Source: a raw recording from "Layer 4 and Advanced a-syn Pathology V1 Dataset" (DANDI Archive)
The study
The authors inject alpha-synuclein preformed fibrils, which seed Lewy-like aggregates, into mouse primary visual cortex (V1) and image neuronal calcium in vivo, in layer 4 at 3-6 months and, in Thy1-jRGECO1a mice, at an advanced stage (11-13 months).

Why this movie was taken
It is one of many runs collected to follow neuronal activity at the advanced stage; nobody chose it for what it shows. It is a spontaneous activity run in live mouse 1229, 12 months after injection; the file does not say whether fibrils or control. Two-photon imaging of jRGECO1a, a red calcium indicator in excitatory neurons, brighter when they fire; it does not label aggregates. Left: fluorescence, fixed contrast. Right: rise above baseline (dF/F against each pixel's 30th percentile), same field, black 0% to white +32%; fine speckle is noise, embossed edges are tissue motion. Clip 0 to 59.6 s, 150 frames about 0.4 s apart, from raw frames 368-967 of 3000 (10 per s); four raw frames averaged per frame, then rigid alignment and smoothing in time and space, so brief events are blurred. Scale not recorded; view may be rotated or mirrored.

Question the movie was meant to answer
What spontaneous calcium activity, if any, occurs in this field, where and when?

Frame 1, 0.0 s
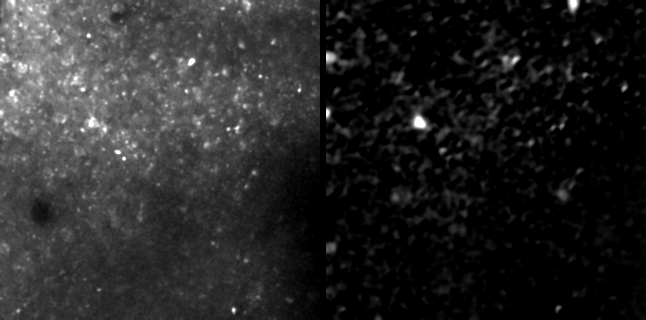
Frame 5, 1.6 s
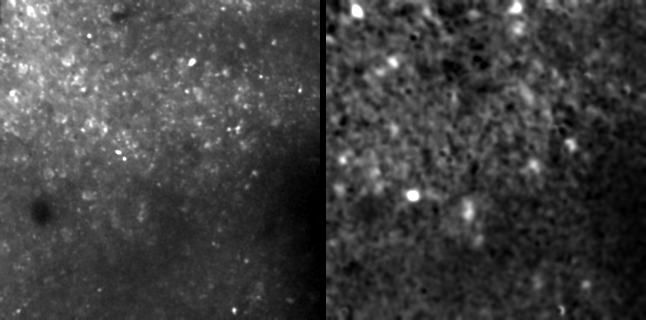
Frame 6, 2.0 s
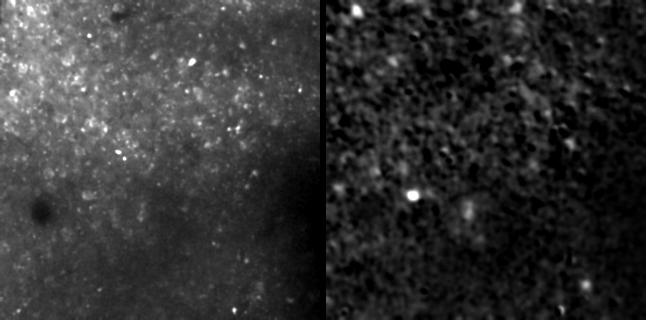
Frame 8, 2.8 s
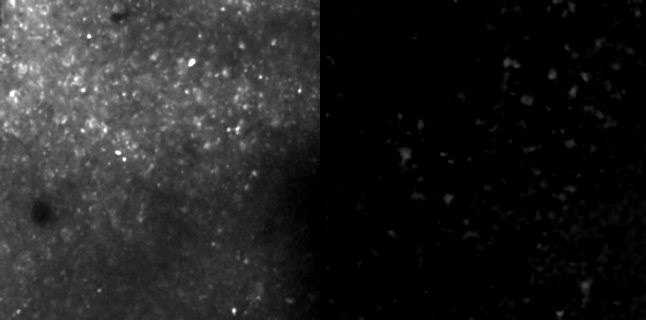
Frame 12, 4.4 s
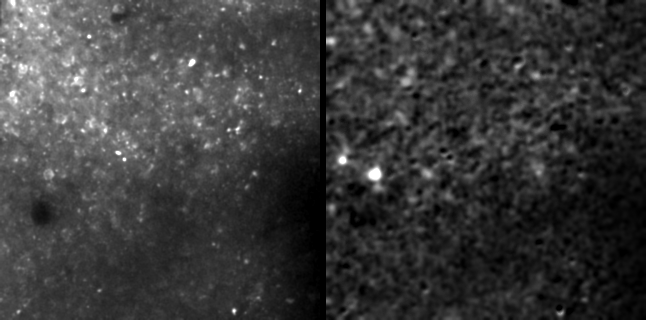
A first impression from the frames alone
One soma bursts four times, always while the neuropil is low. Seen: the same place is strongly raised at 0.0, about 21-22, 34.0 and 54.0-54.4 s, each time with most of the surrounding field near or below baseline. A patch beside it starts at 20.8 s, and a curved trace appears close by in the 38.4-38.8 s trough. Inference: this neuron may escape the shared drive, fire on release from inhibition, or take part in starting the recovery. Other troughs (2.8, 28.4, 46.0 s) pass without it, so a trough alone is not enough. Four events in a minute could be chance, and a repeated axial shift that brings this soma into focus as the field dims would look the same.

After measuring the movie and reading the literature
Nerve cell flashes as its surroundings dim
In one minute of recording from an old mouse's visual cortex, one nerve cell fired four clear bursts that each peaked while the overall glow was low, but searching about 100 spots would turn up so strong an opposition by chance about one time in four.

Tests against the strong claim first. The first reader picked this cell because it looked unusual; among about 100 active sites, a most-negative coupling this strong arises in 24% of common time shifts, and event-based corrections give 11-38%. Negative sites are no commoner than chance (2 of 109, against 14 positive), and 0 of 5 other movies hold one. With the immediate surround as reference p is 0.08. The full 3000 frames, behaviour and axial position were not available.

What is seen: one triangular soma brightens by 20-35% at 0.0, 21.2, 34.0 and 54.0 s and fades within about two seconds, as bursts of spikes reported by jRGECO1a would (inference). None of 26 nearby bright puncta rises with it, in-plane drift is below half a pixel, and it is silent in the field lows near 14 and 42 s. A repeated focus shift is unlikely.

4 of 4 bursts peak with the field in about its lowest quarter. The relation is looser than stated: the first burst began before the clip, and the last began with the field near its median and about to fall. Frame averaging and smoothing blur this order. Of 9 low epochs, 4 adjoin bursts, 2 have weak rises and 3 none.

The field-wide signal is best read as neuropil activity, coherent in V1, although blood volume may contribute.

So the observation holds, but no cause is shown. Escape from shared drive, rebound from inhibition and starting the recovery are all untested; the field rises soon after the burst at 34.0 s but falls on for 1.2 s after that at 21.2 s. The plainest account is a sparse, weakly coupled neuron with coincidence and selection. Soloists are described in visual cortex, and minorities opposed to the majority in sleep and seizures.

One lead survives. In the deepest trough, at 21.2-22 s, three more somata burst within about a second of this one, and these are its only close partners among 108 sites (largest r 0.53, P 0.047). The correlations persist without that trough, but the partners' own anti-coupling does not reach p 0.05, and the group was chosen after the fact. The claim concerns one cell, possibly four, in one minute of one mouse. The record reports nothing of the kind, no paper was found, and the injection group is unknown, so no link to alpha-synuclein can be drawn.

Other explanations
1. Genuine anti-coupling of this neuron, about 27%. For: nominal p 0.013-0.05 for most field definitions, survives removal of the deepest trough. Against: not significant after correction for about 100 sites; four bursts; annulus p 0.08; 3 of 9 low epochs without a response. Mechanism (escape from drive, release from inhibition, triggering recovery) is untested. On triggering the timing is mixed: after 21.2 s the field falls on for about 1.2 s, after 54.0 s for 0.4 s, after 34.0 s it recovers from -1.2 to +4.2% within about 1.6 s.
2. Contrast selection as the sole cause, about 8%: a cell on a dark dF/F field looks isolated. The rise itself is in absolute fluorescence, so this can explain only why it was picked.
3. Repeated axial shift, about 3%. For: field brightness and sharpness are correlated at -0.90, also expected when haze varies over static structure. Against: 0 of 26 puncta rise, calcium-like decay, no common surround pattern, silent at 14 and 42 s. Axial position itself was not measured.
4. Laser or detector gain making the troughs, about 2%. Against: neuropil regions follow the field with slope about 1.0, bright puncta with 0.34-0.60. A blood-volume share in the field signal is not excluded; a vessel-like dark spot also follows, slope 0.72.
PROCESSING. Averaging four raw frames and 1-2-1 smoothing blur onset order by about 0.4-0.8 s, enough to move an onset between high and low field; the 60-s excerpt leaves four events and cuts the first. Neither can create the bursts. The 30th-percentile baseline sets the dark look of the right panel, not the left-panel signal measured here.

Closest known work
Nearest: PMC13171287 (passages read): macaque V1/V4 neurons range from choristers to soloists with coupling near zero, compared with ON-OFF population states. Same: single-neuron firing against population state in visual cortex. Differs: spikes, many neurons and trials; the passages read describe weak coupling, not bursts confined to low field.
PMC11934222 (passages read): a minority of rat frontal neuron pairs anticorrelated in nonREM sleep, through UP-state firing; cites DOWN-state spiking in some neurons (Valero 2021, not opened, searches exhausted).
PMC6557841 (passages read): mouse V1 two-photon and patch; pyramidal soloists and choristers, an uncorrelated SST subtype. Uncoupled rather than anti-coupled.
PMC5519560 (passages read): V1 neuropil coherent over at least 200 um, cells fire stochastically within it.
PMC5955878 (passages read): in absence seizures most V1 neurons and all neuropil patches fall while a smaller pool activates. Differs: seizures, mutant mice.
PMC8643497 (passages read): fibril-seeded mice 9 months after striatal injection, more spontaneous activity and whisking-related synchrony. No trough-firing cells in the passages read.
PMC6181368 (passages read): Thy1-jRGECO1a half-decay 110-180 ms and lysosomal accumulation.
Left as new: at most one further example, plus the untested lead of four somata in one trough.

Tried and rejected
Axial or lateral motion: shifts, template match, sharpness, difference images, 26 puncta. Gain change: slopes by region. Site x 181, y 61 as halo of the bright punctum beside it: punctum changes by at most 1.5%, soma rises 19-26%, ring-like difference image. The event-based population count in a check subtracts a local mean and is biased for sites with shallow neuropil slope, so the regressed version is used. A check stopped at the last movie, which had no sites; a check covers all six. Two planned searches were refused. Correction to my first version: I wrote that the field stays flat after 34.0 s; it recovers.

